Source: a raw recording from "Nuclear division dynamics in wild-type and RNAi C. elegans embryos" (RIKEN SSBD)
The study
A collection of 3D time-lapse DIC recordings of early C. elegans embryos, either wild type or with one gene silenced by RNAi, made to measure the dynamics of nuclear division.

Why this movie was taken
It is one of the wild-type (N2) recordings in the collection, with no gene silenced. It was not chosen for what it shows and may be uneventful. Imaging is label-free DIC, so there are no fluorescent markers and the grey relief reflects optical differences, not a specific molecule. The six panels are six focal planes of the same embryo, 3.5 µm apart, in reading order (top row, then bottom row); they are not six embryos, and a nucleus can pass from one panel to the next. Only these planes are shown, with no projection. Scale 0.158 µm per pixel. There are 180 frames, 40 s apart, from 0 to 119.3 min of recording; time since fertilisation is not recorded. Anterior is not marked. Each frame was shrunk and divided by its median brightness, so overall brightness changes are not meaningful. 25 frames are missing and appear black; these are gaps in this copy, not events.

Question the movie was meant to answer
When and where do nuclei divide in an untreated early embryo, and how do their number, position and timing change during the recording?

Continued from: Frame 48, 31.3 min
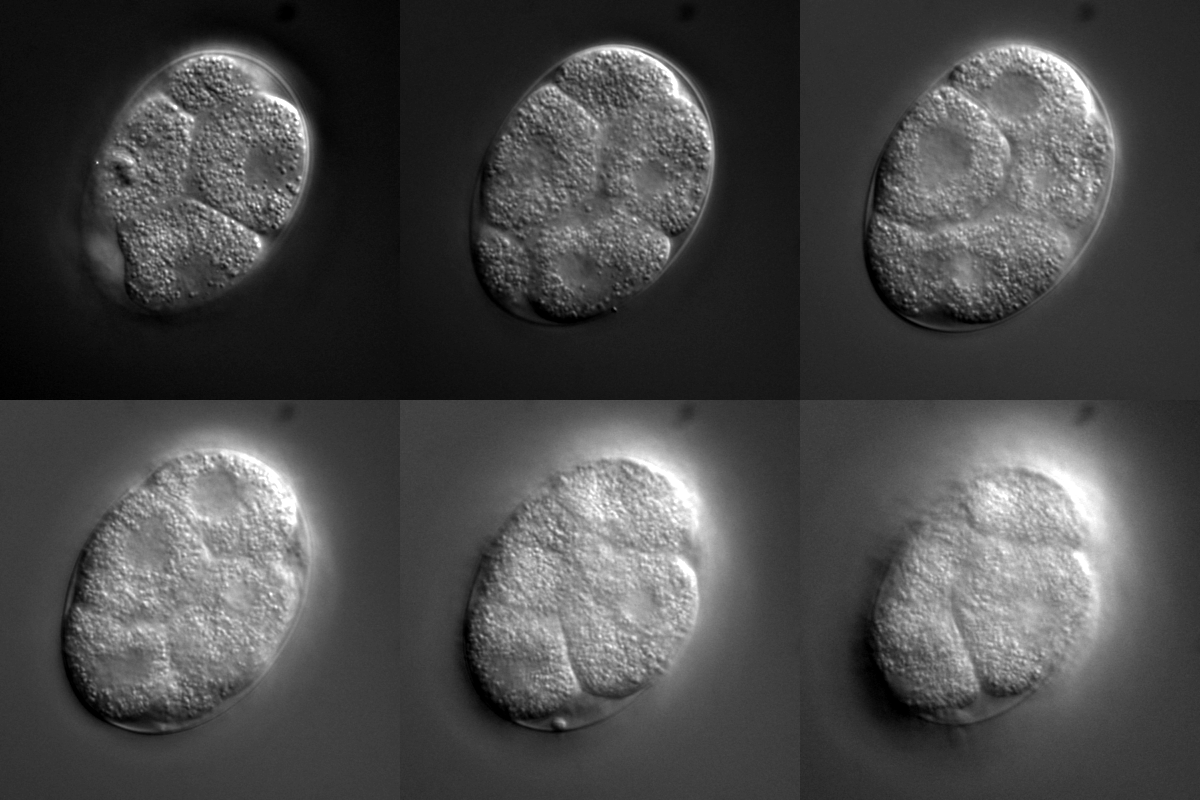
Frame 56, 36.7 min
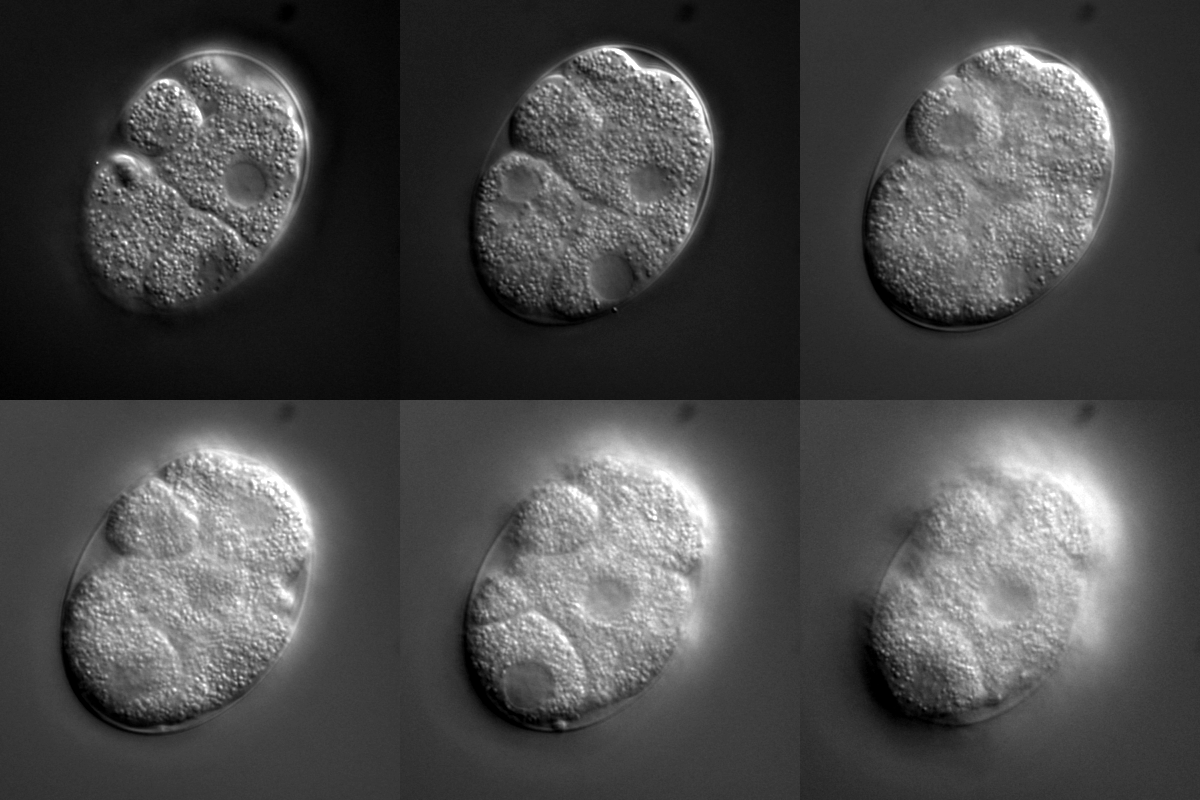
EMS has divided into MS and E, bringing the embryo to seven cells. Its nucleus was shrinking by 32.0 min and had lost its outline by 33.3 min, confirming the earlier prophase reading. A cleft then cut inward from the ventral surface, and by 34.7 min the halves looked separate. The anterior–posterior cut leaves E beside P2. This orientation fits the P2 Wnt and Src signals known from other work to align the EMS spindle and specify endoderm in E. MS and E now have re-forming nuclei, and E is conspicuously rounded, probably because it has not yet flattened against its neighbours.

The four AB granddaughters have completed division and are in interphase: their nuclei are crisp and enlarged, two in shallow planes and two in deeper ones.

P2 kept a clear nucleus through about 34 min, but only a diffuse, drawn-out smooth area remains. It has probably entered mitosis, last as expected for the germline precursor. The notch at its shallow edge could be its boundary with the neighbouring ABp daughter, so cytokinesis is not established.

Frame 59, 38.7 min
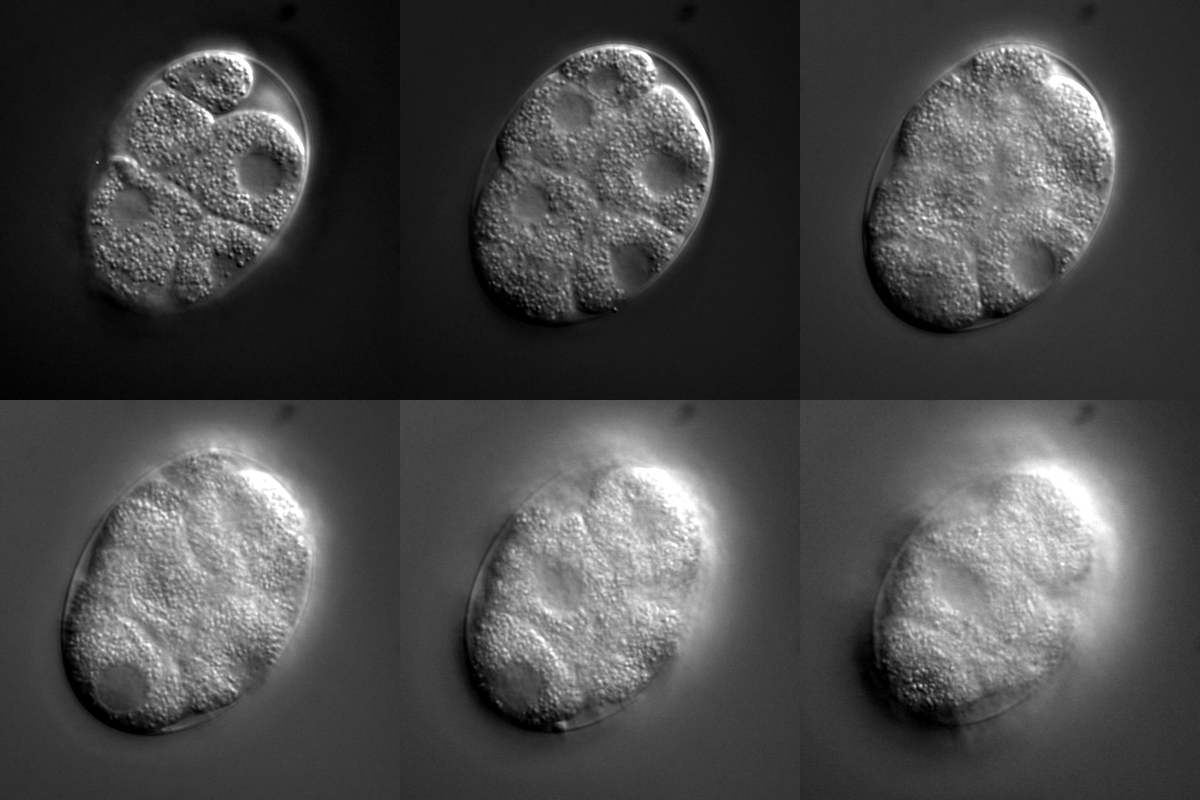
P2 has divided, probably into the somatic cell C and the germline precursor P3, bringing the embryo to eight cells. At 37.3 min a small lobe at the posterior tip was separating beside E in the shallow planes; by 38.0 min it was a compact rounded cell, while a larger cell lay dorsally in the deeper planes. By 38.7 min the small cell has a faint clear area where its nucleus is probably re-forming. Its size and contact with E fit P3; in wild type, P2 reverses its polarity so that P3 forms on the E side.

E has lost its rounded shape and spread against its neighbours as its post-mitotic tension relaxed, and the MS nucleus has moved inward. The deep ABp daughter's nucleus shifted ventrally, matching the known ventral migration of ABpl.

The AB nuclei remain visible, and the shallow pair have enlarged. The shallow ABp daughter now bulges at its posterior end, so these cells are probably nearing prophase.

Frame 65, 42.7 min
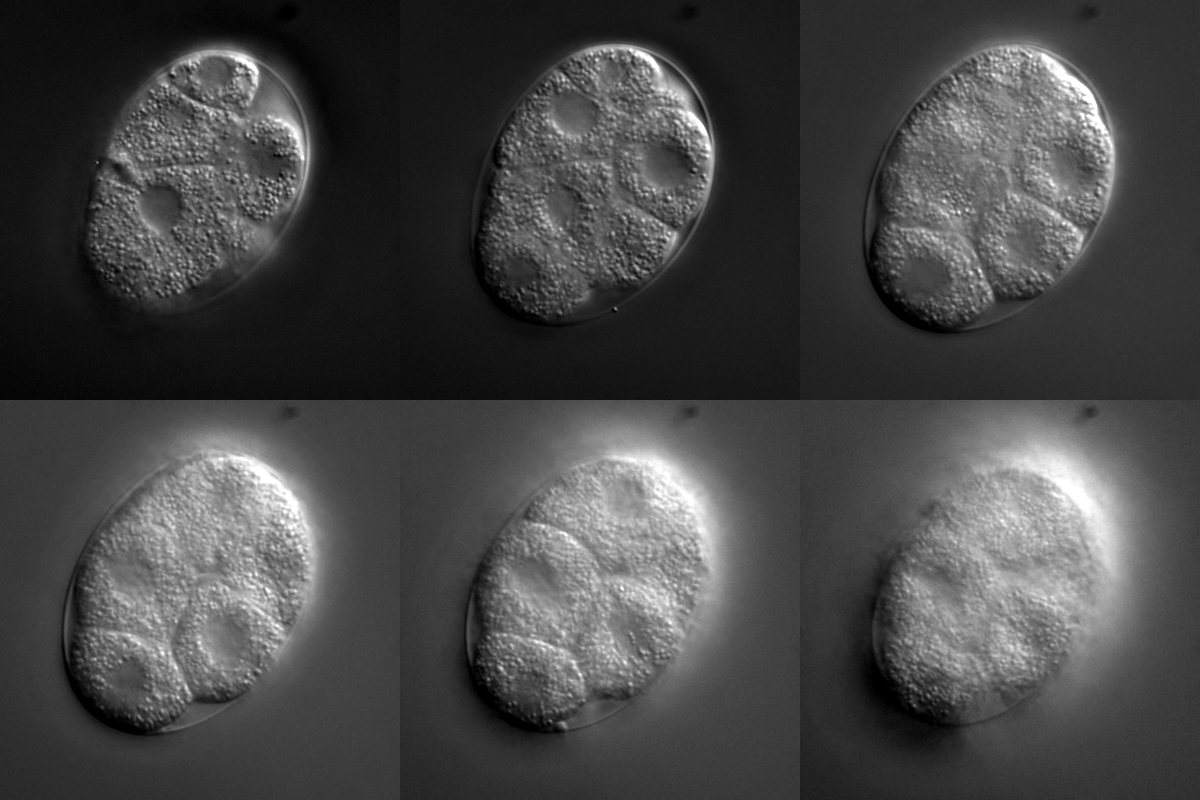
The eight-cell embryo rearranges within its shell while the AB granddaughters prepare for mitosis. At the anterior, the shallow ABa daughter sinks, its nucleus moving from the second and third planes into about the fourth by 42.7 min, while its deeper sister's nucleus rises toward the third. E and the shallow ABp daughter hold their planes, so this is local cell movement, not focus drift. MS spreads into the vacated shallow space and its nucleus moves inward. Cortical flow and changing contacts probably drive the exchange. The deep ABp daughter, the presumed ABpl, keeps its ventral position, supporting the migration noted earlier.

The ABa daughters now have convex borders and softer-edged nuclei inside broad smooth zones, consistent with asters growing in late prophase; envelope breakdown is not certain and no AB cell has furrowed.

MS and E nuclei have enlarged, and P3's is now distinct. A clear area at the deep posterior end is probably C's nucleus, supporting completed P2 division. These later-born cells remain in interphase, preserving the AB lead.

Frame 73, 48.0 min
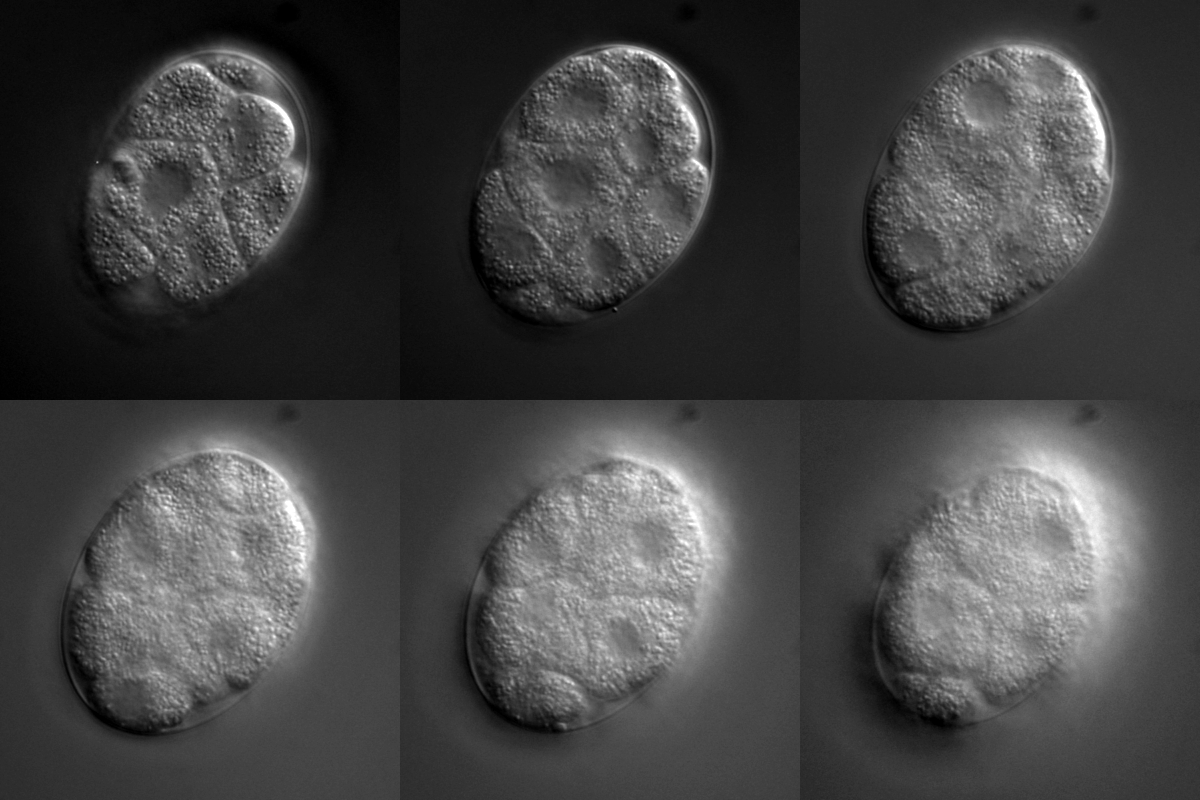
All four AB granddaughters have divided almost together, bringing the embryo to about 12 cells. Their nuclei lost definition after 43.3 min, new clefts appeared by 44.7–45.3 min, and by 48.0 min most daughters have re-forming nuclei. The two anterior cells separated largely through depth, with daughter nuclei now in shallow and deeper planes. The division of the deep-left ABp daughter is harder to see.

This synchrony also tells E from its shallow neighbour. The shallow ABp daughter split with its AB cousins, whereas the cell touching both P3 and MS kept its nucleus throughout, as expected of E. The AB lineage therefore shares one clock even though its four cells now lie in different places with different contacts.

MS and E keep large, crisp nuclei, and C's has become distinct at the deep posterior end. P3 shows no division, and has flattened beneath the posterior shell, perhaps squeezed by its neighbours. AB descendants therefore still run ahead. The new AB cells lost their rounded outlines and packed together by 48.0 min, consistent with cortical relaxation after mitosis.

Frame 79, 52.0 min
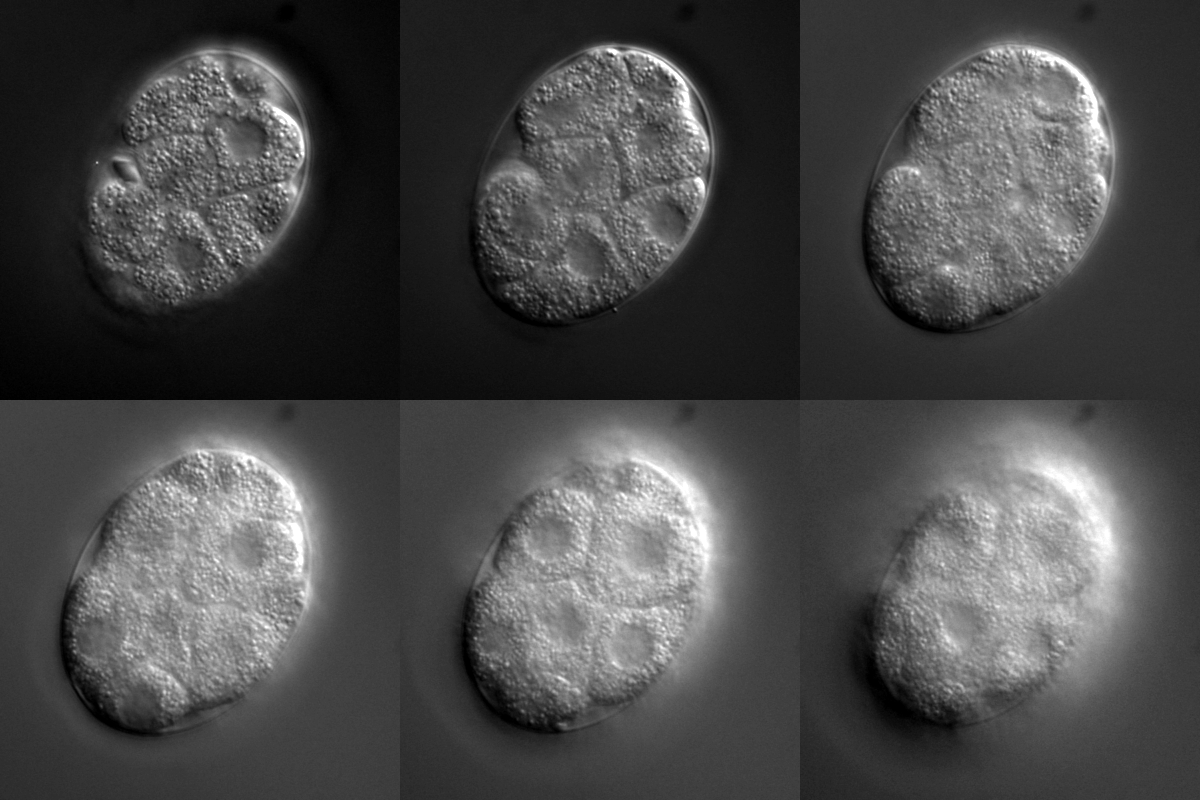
MS and E have entered mitosis in sequence, keeping the EMS lineage behind AB, and MS has apparently already split. MS's large nucleus became irregular between about 49.3 and 50.0 min and lost its outline by 50.7 min, consistent with envelope breakdown. By 52.0 min its territory holds two cells: a rounded one bulging at the anterior-ventral surface and a central one behind it, each with a small clear area. They are probably MSa and MSp, and the embryo has about 13 cells. The nucleus of the neighbouring shallow AB daughter sank toward the fourth plane meanwhile, so the bulge is unlikely to be that cell.

E still had a distinct nucleus at 50.7 min, but by 52.0 min only a diffuse, drawn-out smooth area remains, so it followed MS within one or two minutes. E has not clearly furrowed.

The AB descendants are now in interphase, and their nuclei have become larger and crisper as import continues. C's nucleus has also enlarged, with no sign of breakdown, so C trails MS and E; P3 shows no clear division.

A ventral cleft has opened between the bulging cell and E. Mitotic rounding probably pulled both cells' edges from the shell and loosened contacts there.

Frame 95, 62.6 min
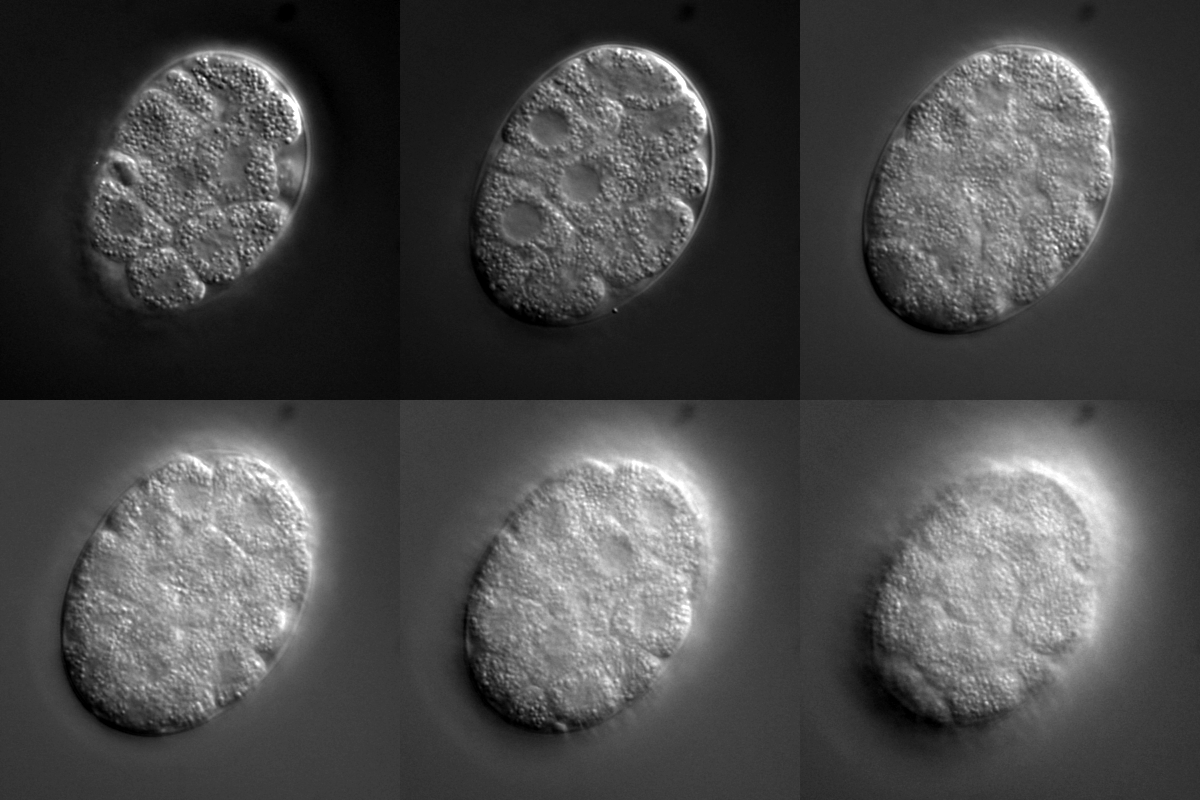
The next AB cohort has entered division, while the MS, E and C daughters remain in interphase, so the lineage clocks have spread further apart. E split just after MS: by 53.3 min a rounded daughter bulged beneath the posterior-ventral shell, while the two MS daughters, one in the anterior-ventral bulge and one beside it, regained clear nuclei. C followed at about 56 min, because a new boundary had set off a deep posterior cell with its own clear area by 56.7–57.3 min. The embryo then had about 15 cells.

AB nuclei were still round and large at 57.3 min. By 60.6 min several had become broad, diffuse clear zones, indicating envelope breakdown. At 62.6 min a small rounded cell has separated at the anterior tip and clefts notch the surface, so anaphase and cytokinesis are under way, about 17 min after the previous AB round.

P3 is now in mitosis as well. Its nucleus, tucked under the posterior shell, shrank by about 60.7 min, and at 62.6 min a smooth, drawn-out spindle region spans the cell without a furrow. The germline precursor is thus again the last of its generation to divide. The MS and E nuclei, including the one in the anterior-ventral bulge, stay crisp through this AB wave, which supports their identities.

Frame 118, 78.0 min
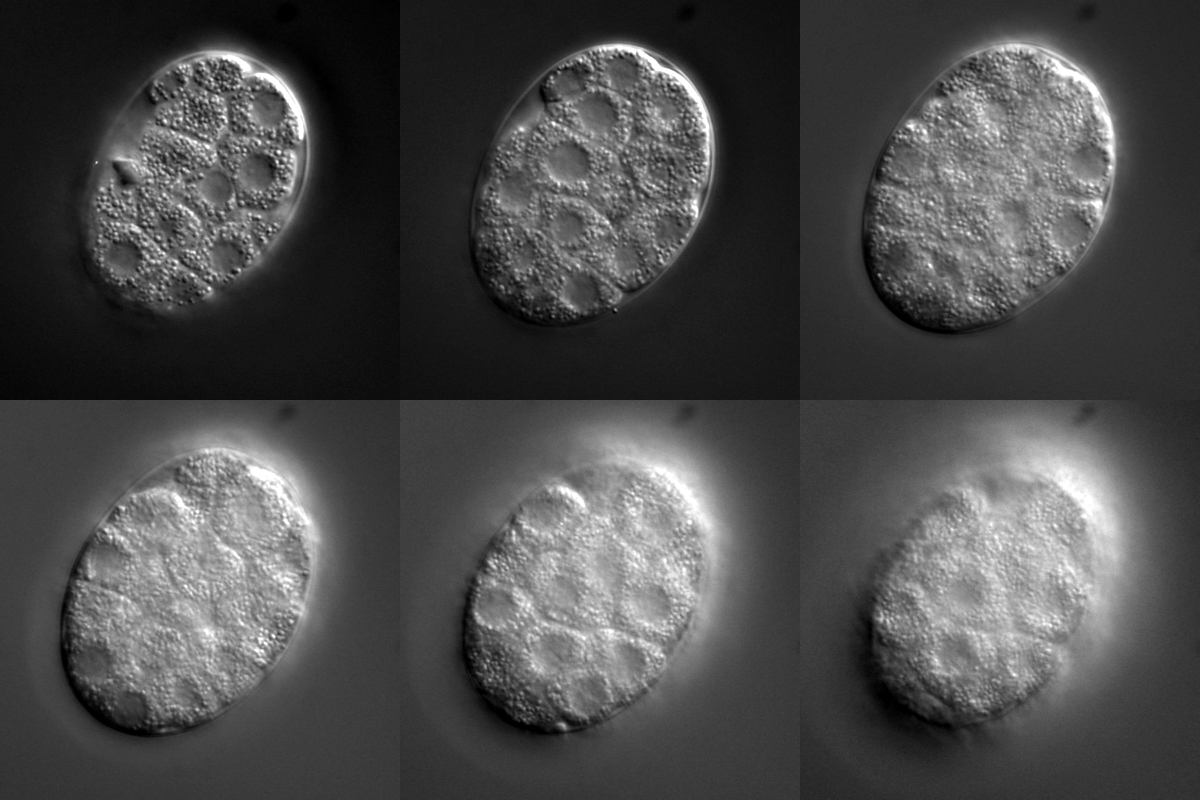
The embryo is probably near the 26-cell stage: the AB wave is complete, P3 and the MS daughters have divided, and the E and C daughters have waited through it. In wild type, gastrulation begins at this stage (PMC3583717). AB nuclei started re-forming by 65.3 min and are now crisp and enlarged through the depth, so these cells are back in interphase.

P3 divided first: by 63.3–64.6 min a small cell was cut off at the posterior tip, next to the posterior E daughter, with a larger sister on the dorsal side. They are probably P4 and D.

The bulging anterior-ventral cell kept a very large nucleus at 68.0 min, which gave way to a broad smooth zone by 70.6 min; its central neighbour lost its nucleus too, and both split at about 72 min. Smaller nuclei occupy their territory by 78.0 min. This timing, about 20 minutes after MS divided, supports calling both cells MS daughters.

Two large posterior-ventral nuclei, probably Ea and Ep, stay intact and have shifted several micrometres anteriorly while a gap opened under the shell. The posterior one also rose a plane, so neither is sinking in depth yet. In wild type, E cells gain a gap phase and internalise by apical actomyosin constriction. Two large deep nuclei, probably C's daughters, also skipped the AB wave, but their rims are now softening.

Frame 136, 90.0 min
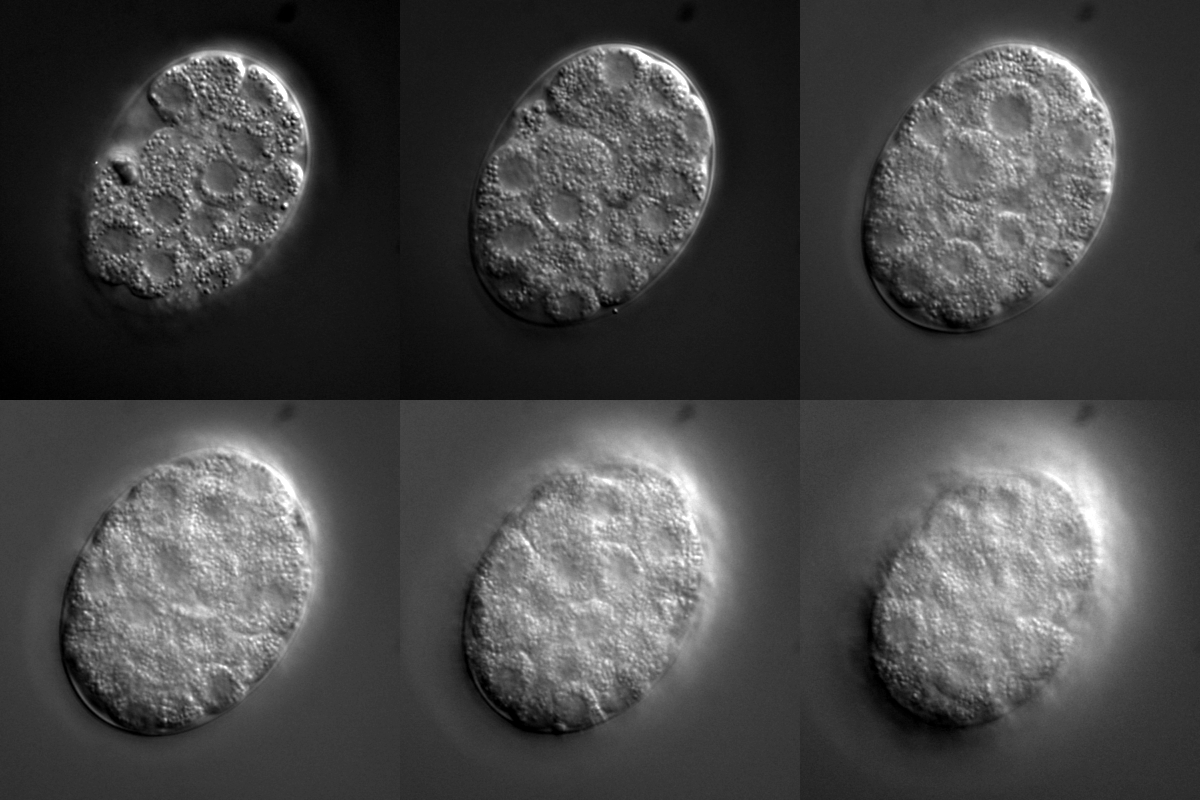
The embryo is carrying its two presumed E daughters inward while the AB cells around them complete another division round. Both large E nuclei, still intact, move from the second plane into the third, about 3.5 µm deeper. The more anterior one goes first, by about 84 min, and the other follows by 87 min. A shallow nucleus nearby holds its plane, so this is local movement, and granular cytoplasm now lies over the E nuclei. This strengthens the case for gastrulation. In other work, apical actomyosin constricts E while neighbouring cells, P4 among them, extend over it (PMC3583717); full covering is not established here.

Many AB nuclei were crisp at 80.0 min but diffuse by 84–86 min; clefts and smaller nuclei follow by 88–90 min, suggesting about 32 AB cells. At roughly 24 min after the last wave, the AB cycle is lengthening.

The two presumed C daughters divided just before this: their large deep nuclei lost their rims by 78.6 min and smaller ones replaced them by about 80.6 min, some 23 min after C divided.

Several shallow ventral nuclei, including a central one that enlarges, skip the AB wave and are probably MS granddaughters. The more anterior E nucleus now looks softer-edged, possibly early prophase.

